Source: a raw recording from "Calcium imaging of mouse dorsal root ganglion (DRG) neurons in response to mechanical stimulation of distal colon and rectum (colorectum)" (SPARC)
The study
The authors remove mouse colorectum with its nerves and T12 to S1 ganglia, keep them alive in warm Krebs solution, and record ganglion neurons while stimulating the colorectum mechanically, then chemically, to characterize colorectal afferents and map where they lie.

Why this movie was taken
It is one of many recordings across mice, ganglia and stimuli, not chosen for its content. It shows the S1 ganglion of a male, 25.8 weeks, zymosan group (not explained in the record). The file name suggests graded distension (steps from 15 to 60 mmHg); onset times are not recorded. VGLUT2 sensory neurons express GCaMP6f, brighter when calcium rises; only a small share serve the colon. Top: widefield fluorescence, reduced in size. Bottom: the same field, aligned, each spot's rise over its baseline relative to its surroundings (black none, white 4%), lightly smoothed. It hides field-wide changes; focus shifts, movement or debris can light it up, and rings or crescents during shifts are probably dust. 175 frames, 0 to 34.8 s, one in 12 kept, so brief events can be missed. Scale not recorded; the listed frame rate does not fit.

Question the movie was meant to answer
Do any neurons in this ganglion change calcium during the recording, and if so, where and when?

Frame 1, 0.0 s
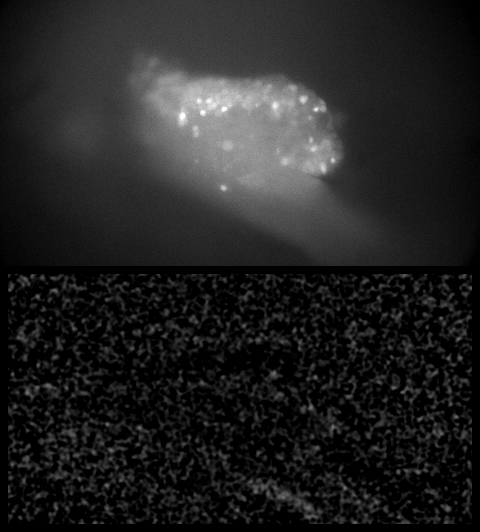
The S1 dorsal root ganglion holds the cell bodies of sensory neurons, each with one axon that splits into a branch to the periphery and a branch to the spinal cord. A few of them serve the colorectum. In such afferents, stretch of the gut wall opens mechanically gated channels in the endings, and the spikes travel centrally past the ganglion. When spikes invade the cell body, voltage-gated calcium channels open and GCaMP6f brightens within a fraction of a second, then fades as calcium is cleared. Distension should therefore pick out the few neurons wired to the colon.

Here, VGLUT2 neurons pack the ganglion's upper margin and one rounded end, while the smoother, paler middle is probably axon bundles, continuing into the nerve or root that trails away below. A few dozen somata already stand out, but steady brightness alone could reflect more GCaMP, higher resting calcium, injury or better focus, so it does not show firing.

The ganglion looks quiet: the change map is mostly noise. Faint specks match bright somata near the rounded end, too weak to separate from slight movement, and the diffuse streak along the nerve's edge, without cell shape, probably is movement too. No neuron is clearly responding yet.

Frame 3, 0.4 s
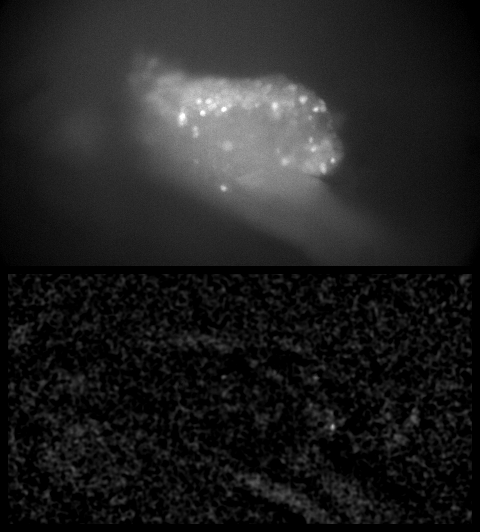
The ganglion lies still and no neuron shows a measurable calcium rise over these 0.4 s. The one spot that catches the eye is a small, already bright neuron at the outer rim of the rounded end. Its fluorescence relative to its neighbours changes by less than 1%, within its own frame-to-frame scatter, so its spot growing clearer in the smoothed change map is not evidence that spikes are invading the soma and adding calcium faster than it is cleared.

This cell sits at the tissue edge, where a slight shift or refocus would alter its signal most, and the band along the nerve's edge and faint patches outside the ganglion show that the map also picks up changes without any cell behind them. If the neuron were firing, the cause could be colorectal stretch or spontaneous activity, and without an onset time the two could not be separated. The rest of the ganglion shows no clear response.

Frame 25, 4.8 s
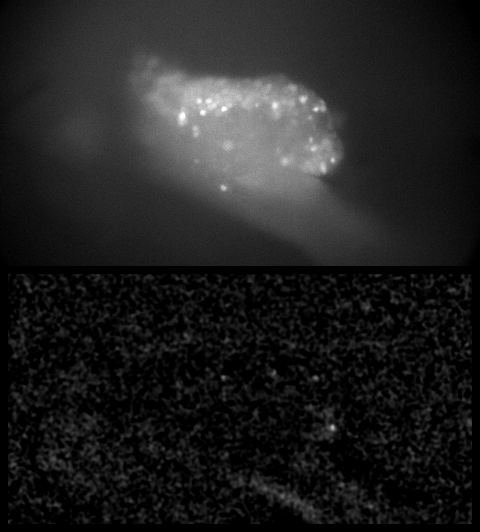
The ganglion has no new responder over these 4.4 s, and it stays mechanically still. The rim neuron of the rounded end keeps its faint spot on the change map, but its brightness relative to its neighbours is flat, with neither a step nor a decay. After a few spikes, GCaMP6f should dim over roughly a second or so as calcium is pumped out and buffered, and a steady low-rate discharge should show some fluctuation; neither is seen. An unchanging spot tells us that this cell is bright against a baseline taken from the whole recording, not that calcium has risen.

A faint haze covers the neighbouring somata, and weak specks persist on three other bright somata along the upper margin, while the band on the nerve's edge also remains. None of those three somata changes beyond its own scatter. Nothing here looks like recruitment of colorectal afferents by a pressure step.

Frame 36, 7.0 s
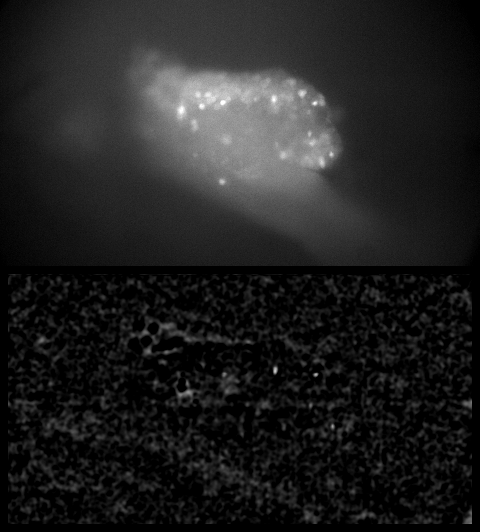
The whole ganglion is jerked between 6.8 and 7.0 s, after about two quiet seconds, and this movement, not firing, dominates the change. All the somata shift together toward the upper margin by about one small soma's diameter, and the end opposite the rounded one blurs while the upper part near the rounded end sharpens, so the tissue has probably also tilted or changed depth. A pull through the attached nerve is possible, for example from a pressure step moving the colorectum, but the frames do not show the cause.

Two somata along the upper margin, both earlier faint specks, brighten abruptly by about 2% as the tissue moves. Spikes evoked by stretch could do this within a fraction of a second, but so could the sharper focus in just this part of the ganglion. They become candidates only if they rise and decay while the tissue stays still. The dark-centred outlines at the blurred end are not cell responses.

The rim neuron's faint spot weakens in the same step, as does the nerve-edge band, without any change in the cell beyond its scatter.

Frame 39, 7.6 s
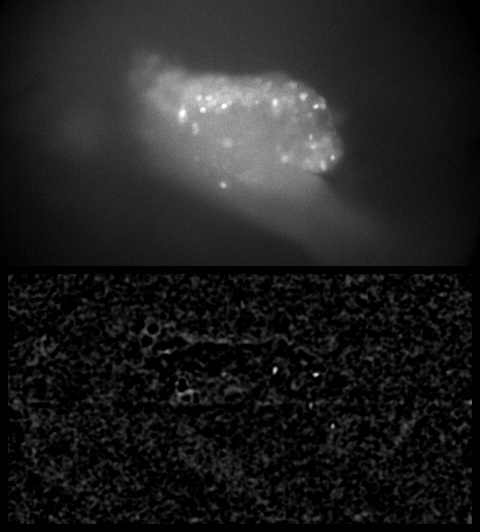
The ganglion is settling back after the pull: all the somata move together away from the upper margin, quickly at first and then more slowly, as expected of elastic tissue relaxing on its nerve. The dark-centred outlines at the blurred end shrink and weaken as it returns, which supports reading them as displacement and not inhibition or calcium loss.

The two upper-margin neurons do not fade with those outlines. The one midway along holds its signal and the one nearer the rounded end strengthens slightly, which modestly raises the case for real calcium entry, since continued spiking would keep GCaMP6f bright. But the rim neuron also regains its spot as the tissue returns, and a small neighbour in the rounded end becomes faintly visible. Several small, bright cells changing alongside the movement still suggests sharper focus or a slight misalignment. A decay after the ganglion comes to rest would be better evidence for firing; none is seen yet.

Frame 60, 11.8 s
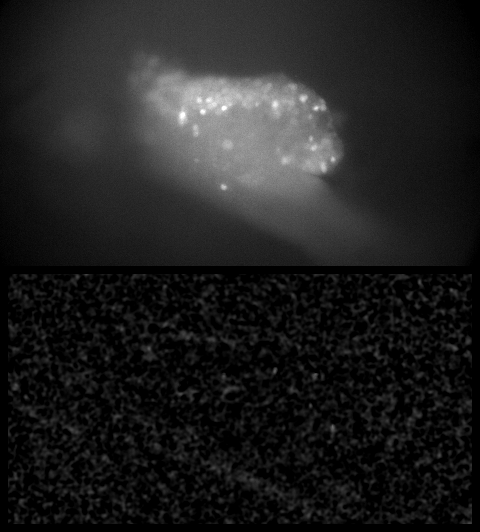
The ganglion holds its displaced position for almost four seconds and is then released in one step between 11.6 and 11.8 s, returning most of the way to its start and taking the apparent neuronal signals with it. The two upper-margin neurons stay about 2% up until 11.6 s, then fall to near their resting level within that single 0.2 s step, together with the small neighbour in the rounded end and the outlines at the blurred end. The rim neuron's spot weakens less, and the nerve-edge band faintly returns.

Calcium clearance should differ among cells and usually leaves a tail; single spikes in mouse ganglion neurons decay with a time constant near 0.7 s with the slower GCaMP6s (PMC5898788), and GCaMP6f is faster but not instantaneous. This shared, square-shaped change therefore points to displacement or refocus, and the neurons' persistence after the first jerk no longer counts for calcium entry. The tissue was held, then released. A pressure step applied and withdrawn could do that, and afferents firing only during it remain possible, but there is no separate decay at rest to show it. No neuron is convincingly active yet.

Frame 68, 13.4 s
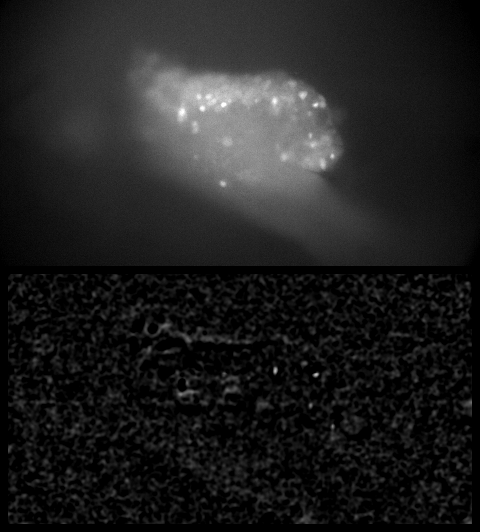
The ganglion is tugged a second time, between 13.2 and 13.4 s, by a quick jerk toward the upper margin like the first. It had not been at rest before that: after the release at 11.8 s all the somata crept back toward the upper margin for about a second, as stretched tissue might recoil, and then paused from 12.8 to 13.2 s. A second pressure step on the colorectum could tug the nerve this way, but so could any repeated movement of the preparation.

The same two upper-margin neurons brighten again with the jerk, and the small neighbour in the rounded end returns more faintly. The slow creep had already brought the ganglion back about as far toward the margin as during the first hold without lighting them up, so place along that direction alone does not set their brightness; tilt, depth or spikes at each stretch could. Colorectal afferents that fire at each stretch would repeat like this. However, the outlines at the blurred end reappear at the same time, with a dark core and bright edge at one large bright soma, while the nerve-edge band fades, which favours altered focus. The rim neuron barely changes. Neither candidate has yet decayed on its own.

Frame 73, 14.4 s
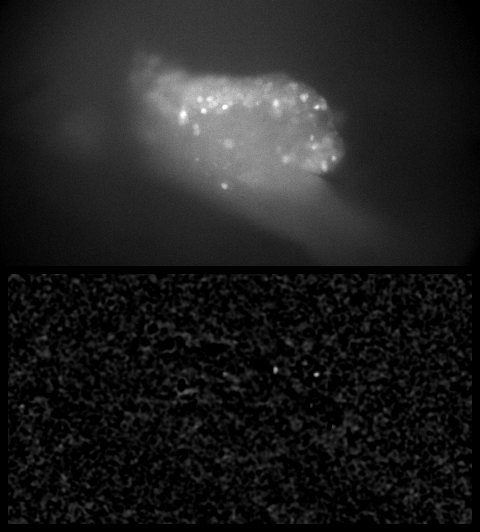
The ganglion eases back partway from its second pull, moving mainly between 13.4 and 13.8 s and then coming almost to rest, much as it did after the first. A pressure overshoot followed by a held step could tug the nerve this way, but the cause is still unseen.

The two upper-margin neurons keep nearly all their signal while the outlines at the blurred end shrink. Sustained firing in stretch-sensitive afferents could hold GCaMP6f bright like this, and the separation from the outlines counts slightly for calcium. The same persistence after the first pull ended with the tissue's release, however, so a lasting change in focus or alignment fits equally well.

The small neighbour in the rounded end and the rim neuron fade gradually, nearly to noise by 14.4 s. Calcium clearance could take this long, but their weak signals fall as the outlines also subside, so settling tissue is the simpler explanation. No response is established.

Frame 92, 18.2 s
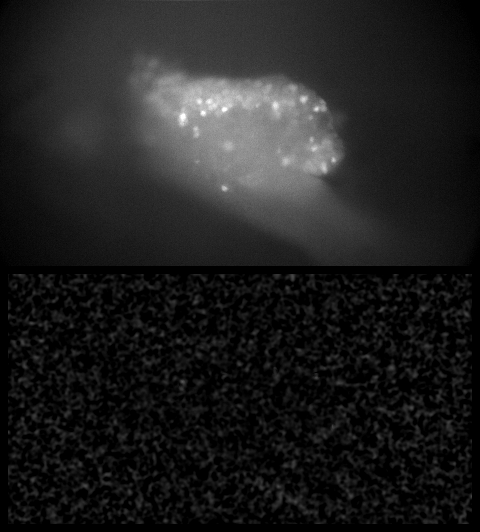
The ganglion is held displaced for about three and a half more seconds, drifting slowly, then is released in one step between 18.0 and 18.2 s, and both upper-margin neurons lose their signal in that same step. Through the hold they dim slightly but stay clear. Spike-frequency adaptation in stretch-sensitive afferents could produce such a modest decline, but the tissue drifts back over the same seconds, so a slow change in focus could too. Their fall to the resting level within 0.2 s leaves no visible tail of calcium clearance.

A third bright soma between them behaves the same way: it stays roughly 1.5% up for most of the hold and drops with the release, although its spot on the change map comes and goes. A curved outline passes beside it at 15.6 s. Three cells in one small region sharing one square time course is more likely to reflect that region's focus than three afferents starting and stopping together.

Two holds of just under five seconds suggest a repeated, imposed stimulus, perhaps a pressure step. Firing confined to each hold remains possible, but these signals still favour displacement, and no neuron is convincingly active.

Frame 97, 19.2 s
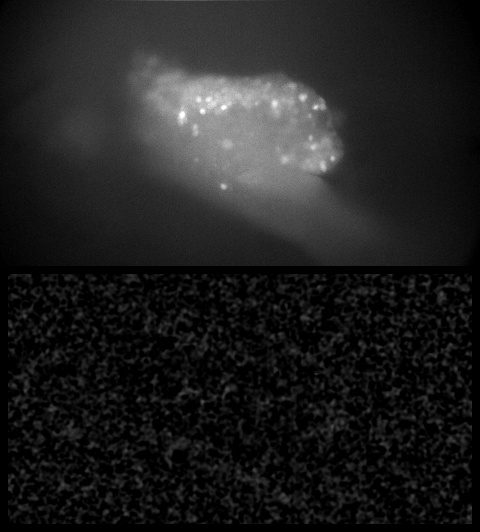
The ganglion has been released a second time, and no neuron shows a calcium rise. Both upper-margin neurons stay at the noise level for the full second. Had they fired through the hold, some GCaMP6f brightness could have lingered as calcium was cleared, and a discharge at release could have added a new rise; neither is visible, though a short, weak transient could be missed.

The tissue is not still: all the somata creep back toward the upper margin, by about a quarter of a small soma's width and farther than the release step itself, much as they did after the first release. This is probably elastic recoil of the ganglion and its nerve. The creep carries the ganglion about as far toward the margin as during the hold without bringing the two neurons' signals back, so any effect of movement on them must come from tilt or a change in depth more than from this sideways shift.

A diffuse patch beside the rim neuron appears at 18.4 s with the nerve-edge band, and both then weaken. Their shared timing and lack of cell shape fit settling tissue better than firing.

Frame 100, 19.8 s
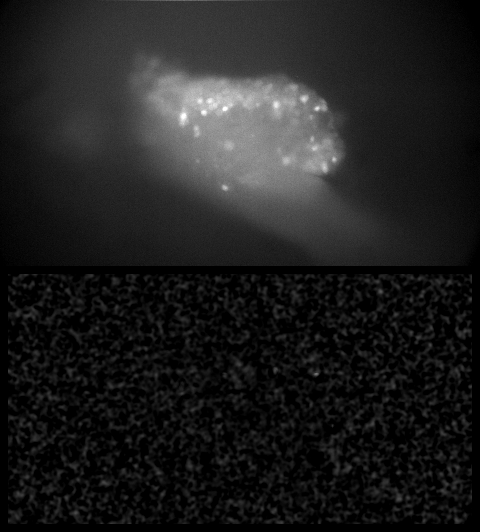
The ganglion is tugged a third time: its recoil toward the upper margin stops at 19.4 s, and by 19.8 s all the somata have shifted together away from that margin and toward the rounded end, by about as much as at the earlier releases. The spacing, a little over six seconds since the second tug, fits a repeated stimulus, although this time there is no jerk toward the margin first.

The upper-margin neuron nearer the rounded end brightens with the move, faintly at 19.6 s and more clearly by 19.8 s. Spikes could raise GCaMP6f this quickly in an afferent stretched by a new pressure step. However, the rise is only about 1% and is brightest along one side of the soma, whereas calcium entering during firing should brighten most of the cell body. Fainter specks also emerge at two other bright somata along the margin, so misalignment or refocusing of small bright cells is more likely.

The diffuse patch beside the rim neuron fades, as expected of shifting tissue. No neuron is convincingly active.

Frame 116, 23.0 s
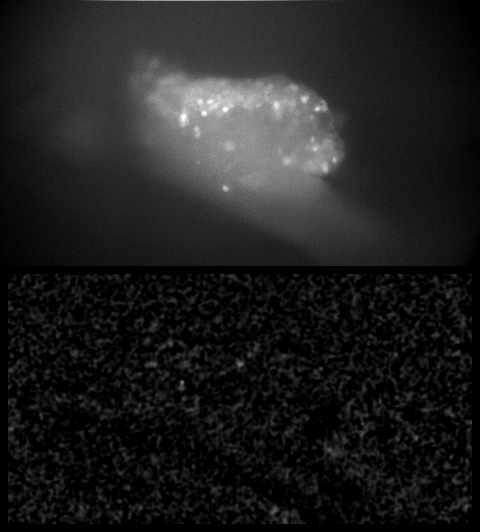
The ganglion is held in its third displaced position for these three seconds, and no neuron shows a rise and decay of its own. After the tug the somata stay shifted toward the rounded end with hardly any drift, so this is a hold like the first two and not a return to rest. The upper-margin neuron nearer the rounded end loses its brighter edge by 20.4 s and leaves faint stripes across the soma, a pattern expected from imperfect alignment and not from calcium filling a cell body. Neither upper-margin neuron repeats the sustained 2% rise of the earlier holds, which weakens the case that they are distension-sensitive afferents.

The large bright soma at the blurred end carries a weak signal from 20.4 s onward, split into two points. The nerve-edge signal and the diffuse patch near the rim neuron return over the same period, so displacement probably explains all three.

A compact spot within the upper cell layer stands out from about 22.4 s. It lies on a dim but distinct soma, which has been brightening very slowly since about the first hold and is now some 2% above its start relative to its surroundings. Spikes would raise GCaMP6f far faster, so a slow calcium rise or a focus drift is likelier than a burst.

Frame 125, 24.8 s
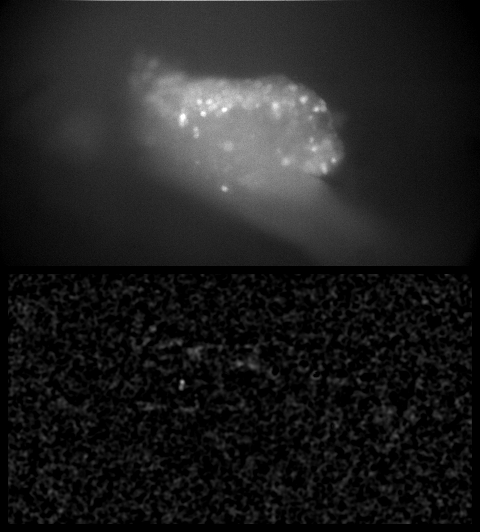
The ganglion is released from its third hold: it rests nearly still until 24.4 s, then slips away from the rounded end by 24.8 s, reversing most of that part of the shift that began at 19.4 s. No neuron answers with a clear response. The hold of about five seconds matches the two earlier ones, which strengthens the case for a repeated, imposed stimulus such as a distension step.

The dim soma in the upper cell layer keeps its slow climb through the hold, to about 2.5% above its start, and shows no step or decay at release; a diffuse patch appears beside its spot as the tissue moves. A calcium transient driven by the distension is therefore not supported. The bright soma at the blurred end strengthens a little but remains split in two, unlike a filled cell body. Dark-centred crescents appear at three bright somata near the rounded end with the shift, and the patch near the rim neuron and the nerve-edge band fade, all favouring displacement over firing.

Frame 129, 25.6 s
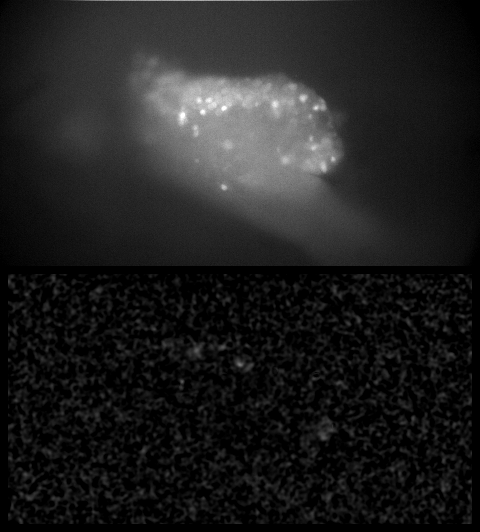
The ganglion recoils toward its upper margin after the third release, as it did after the first two, and no neuron shows a clear firing response. The large bright soma at the blurred end loses its split signal steadily, almost to noise by 25.6 s. Calcium clearance could take this long, but the crescents at the bright somata near the rounded end fade over the same period, so returning alignment explains both more simply.

The spot on the dim soma within the upper cell layer looks sharper from 25.2 s and holds to 25.6 s, with a fainter patch beside it, but the soma's brightness relative to its surroundings is unchanged. Because it has now passed through a release and recoil without falling, it does not follow the ganglion's position as the other signals do. Sustained raised calcium in this neuron is possible; without a decay, a slow focus change remains as likely.

The diffuse patch near the rim neuron also returns, spread over several cells as the tissue shifts, unlike one neuron filling with calcium.

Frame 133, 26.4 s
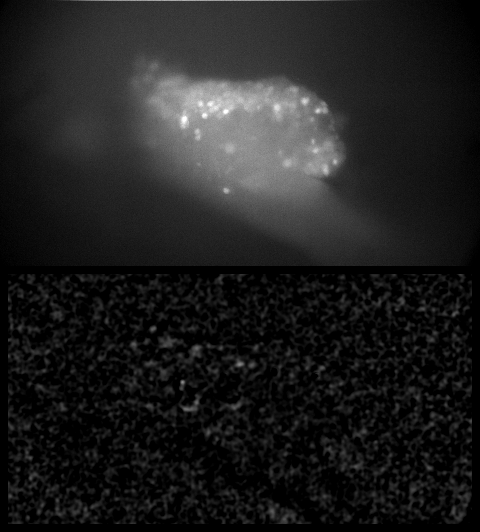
The ganglion is tugged by a fourth step of a repeated stimulus. Its recoil ends near 26.0 s, and by 26.4 s all the somata have shifted together away from the upper margin and toward the rounded end, as at 19.8 s but farther. The onsets, near 6.8, 13.2, 19.5 and 26.1 s, are about 6.5 s apart, and the earlier holds lasted just under five seconds. This fits graded colorectal distension, which in the same kind of preparation is given as 5 s steps of 15, 30, 45 and 60 mmHg (PMC6513768); the pressure itself is not shown here.

No neuron clearly fires at this onset. The large bright soma at the blurred end brightens again as two points, and new curved outlines appear below it, beside somata instead of filling them, so displacement or dust explains them better than calcium entry.

The spot on the dim soma within the upper cell layer predates the shift and persists without a clear step, and its neighbour becomes more compact. This is not a stimulus-locked response, though sustained calcium in a dim neuron remains possible. The patch near the rim neuron fades before the main shift, so that movement did not cause its loss.

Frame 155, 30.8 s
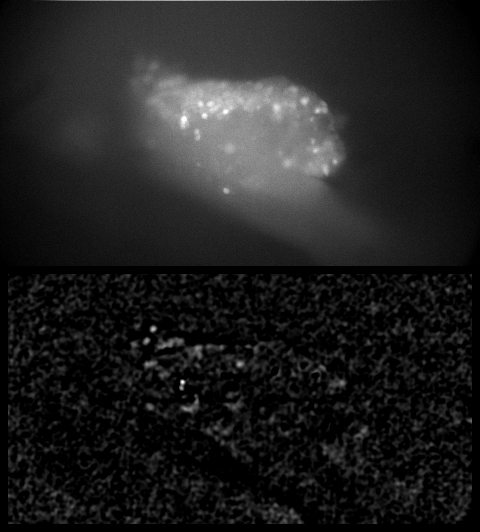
The ganglion is held displaced through these four seconds, much as in the earlier holds, and no neuron shows a rise and decay of its own. By 27.2 s the large bright soma at the blurred end strengthens but stays split into two points. At the same time, about three dim, out-of-focus somata at that end's tip brighten as compact spots. Slowly adapting colorectal afferents could fire through a held distension and keep GCaMP6f bright like this, so these dim cells deserve attention.

However, a streak along the upper tissue edge appears with them, and dark-centred crescents return at bright somata near the rounded end. All then stay almost constant to 30.8 s, favouring tilt or refocus of the tissue over calcium entry, which would probably differ among cells. The spot within the upper cell layer persists without a clear transient, while its neighbour fades.

Loss of the tip signals in one step if the tissue returns would support displacement; a slower decay at rest would support firing.

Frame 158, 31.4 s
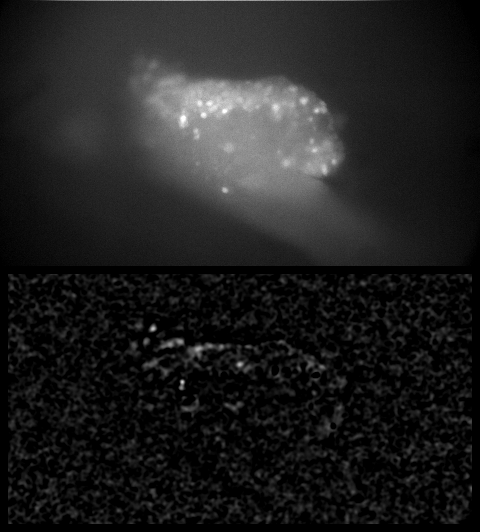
The ganglion is probably being released from the fourth pull: from about 31.0 s all the somata slip together away from the rounded end and slightly toward the upper margin, reversing the 26.2 s shift. The roughly five-second hold matches the earlier ones, strengthening the case for a repeated, imposed stimulus, though no pressure is shown.

The dim neurons at the blurred end's tip fade only partly, one staying clear, and the large bright soma keeps its two points. Calcium clearing slowly after afferent firing could leave such a remainder, but an incomplete return of the tissue could too, so the test set earlier is still undecided.

Displacement explains the other changes better. The upper-edge streak lengthens toward the rounded end, dark cores deepen at bright somata there, and one appears at the rim neuron within a diffuse patch, probably showing misalignment instead of calcium loss. The spot in the upper cell layer persists unchanged through the movement, so it shows no stimulus-locked response. No neuron is convincingly active.

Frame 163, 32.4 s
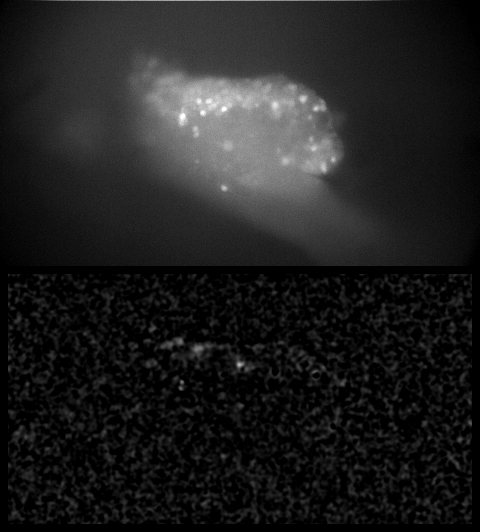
The ganglion completes its release from the fourth pull, with a further step toward the upper margin between 31.4 and 31.6 s and then a slower recoil, and no neuron shows a separate calcium response. The dim neurons at the blurred end's tip lose most of their signal over these same frames, falling while the tissue slides back and slowing as it slows. GCaMP6f could dim at about this rate as calcium is cleared after firing, but the tissue is still moving, so this is not the decay at rest that would support it. The large bright soma's two points, the upper-edge streak and the patch around the rim neuron weaken over the same period, so a gradual return of alignment and focus is the simpler explanation for all of them.

The spot in the upper cell layer does not fade with the others: the dim soma beneath it stays about 3% above its starting level throughout. Its independence from the release sets it apart from the displacement signals and would suit a neuron with raised calcium, but it also shows no change with the stimulus. Two diffuse patches along the upper edge also remain, spread over several cells, probably residual displacement.

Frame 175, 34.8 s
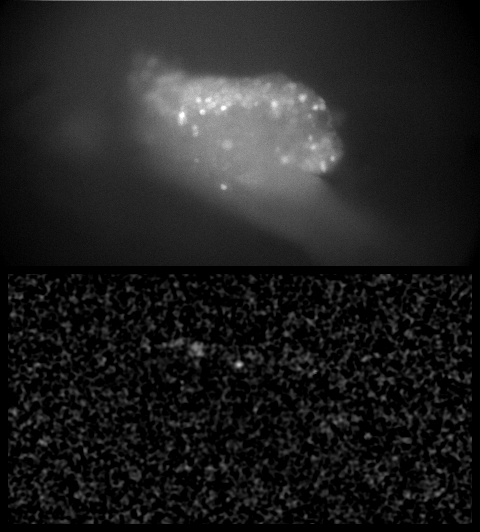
The ganglion recoils toward rest as the recording ends, and no neuron shows a calcium transient. The somata creep slightly farther toward the upper margin, as after each earlier release. Another pull on the earlier 6.5 s rhythm would be due near 32.7 s, but none appears. Four holds of about five seconds match a series of four pressure steps between 15 and 60 mmHg, although no pressure trace confirms it.

The large bright soma's two points fade to near noise as the tissue settles, while weak dark cores and a diffuse patch come and go around the rim neuron, all fitting residual misalignment better than calcium clearance.

The spot in the upper cell layer stays compact to the end, with its diffuse neighbour. The dim soma beneath it has brightened gradually since about the first hold and is now near a plateau about 3.5% above its start relative to its surroundings. It outlasts every pull and release without decaying, so brief afferent firing is unlikely; a slow rise in resting calcium or a lasting focus change remain possible. No neuron here convincingly responds to the probable distension, although weak or brief responses hidden by movement cannot be excluded.

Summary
In this S1 ganglion, each sensory neuron's axon joins the periphery to the spinal cord, and only a few neurons serve the colorectum; in earlier work in this kind of preparation only 8.3% of the colorectal afferents recorded were in S1 (PMC6513768). Gut stretch should make those afferents fire; spikes invading the soma would admit calcium and brighten GCaMP6f.

The movie shows mainly a ganglion being moved. Tugs begin near 6.8, 13.2, 19.5 and 26.1 s, each is held just under five seconds, and each release is followed by a slow creep toward the upper margin. The first two start with a jerk toward that margin; the held position lies farther toward the rounded end each time. Two upper-margin neurons, and a third between them, brighten by up to 2% in the first two holds and fall to rest within one 0.2 s step at each release. Dim neurons at the blurred end brighten in the fourth hold and fade as the tissue slides back. Sharpness changes across whole regions with the same steps, so refocus fits better than firing. One dim soma in the upper cell layer brightens slowly from about the first hold, stands out from 22.4 s, and stays up to 34.8 s.

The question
Probably not, within what this recording can show. No neuron has a calcium rise and decay separate from movement. A neuron in another S1 recording of this dataset does (up 4% within 0.2 s, fading over more than a second), and a rise of that size would have been detectable here in almost any cell. The upper-margin neurons (up at 7.0 to 11.6 s and 13.4 to 18.0 s) stay near or below their starting level in the third hold and dip below it in the fourth, whereas afferents that respond to low pressures also respond to higher ones (PMC6513768). The only change not tied to position is the upper-layer soma, about 3.5% up by the end relative to its surroundings, without decay or stimulus locking. Weak responses, or brief ones between the kept frames, could be missed, and pressure times are unknown.

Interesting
1. The upper-layer soma climbs for some 20 s, too slowly for a burst of spikes. It may be a neuron with slowly rising calcium; focus drift is the alternative, and the matching place drifts steadily downward in another distension recording of this ganglion. Confidence is low. A focal stack and a calcium-insensitive red marker would help, as would blocking spikes with tetrodotoxin and lidocaine (some sensory neurons have resistant sodium channels).

2. The tugs very probably are the distension: another distension recording of this ganglion shows four steps at nearly the same times, and one with fluid flow shows almost no shift. The shift toward the rounded end grows from hold to hold, as rising pressure would predict. Such a pull might itself excite somata or axons. Pressure recorded with the imaging, and tugging the nerve without distension, would test this.

3. A few dozen somata stay much brighter than their neighbours throughout. This could mean more GCaMP, higher resting calcium or injury; the brightness is certain, the cause is not. A ratiometric calcium dye, a high-potassium challenge and a dead-cell stain would separate these.

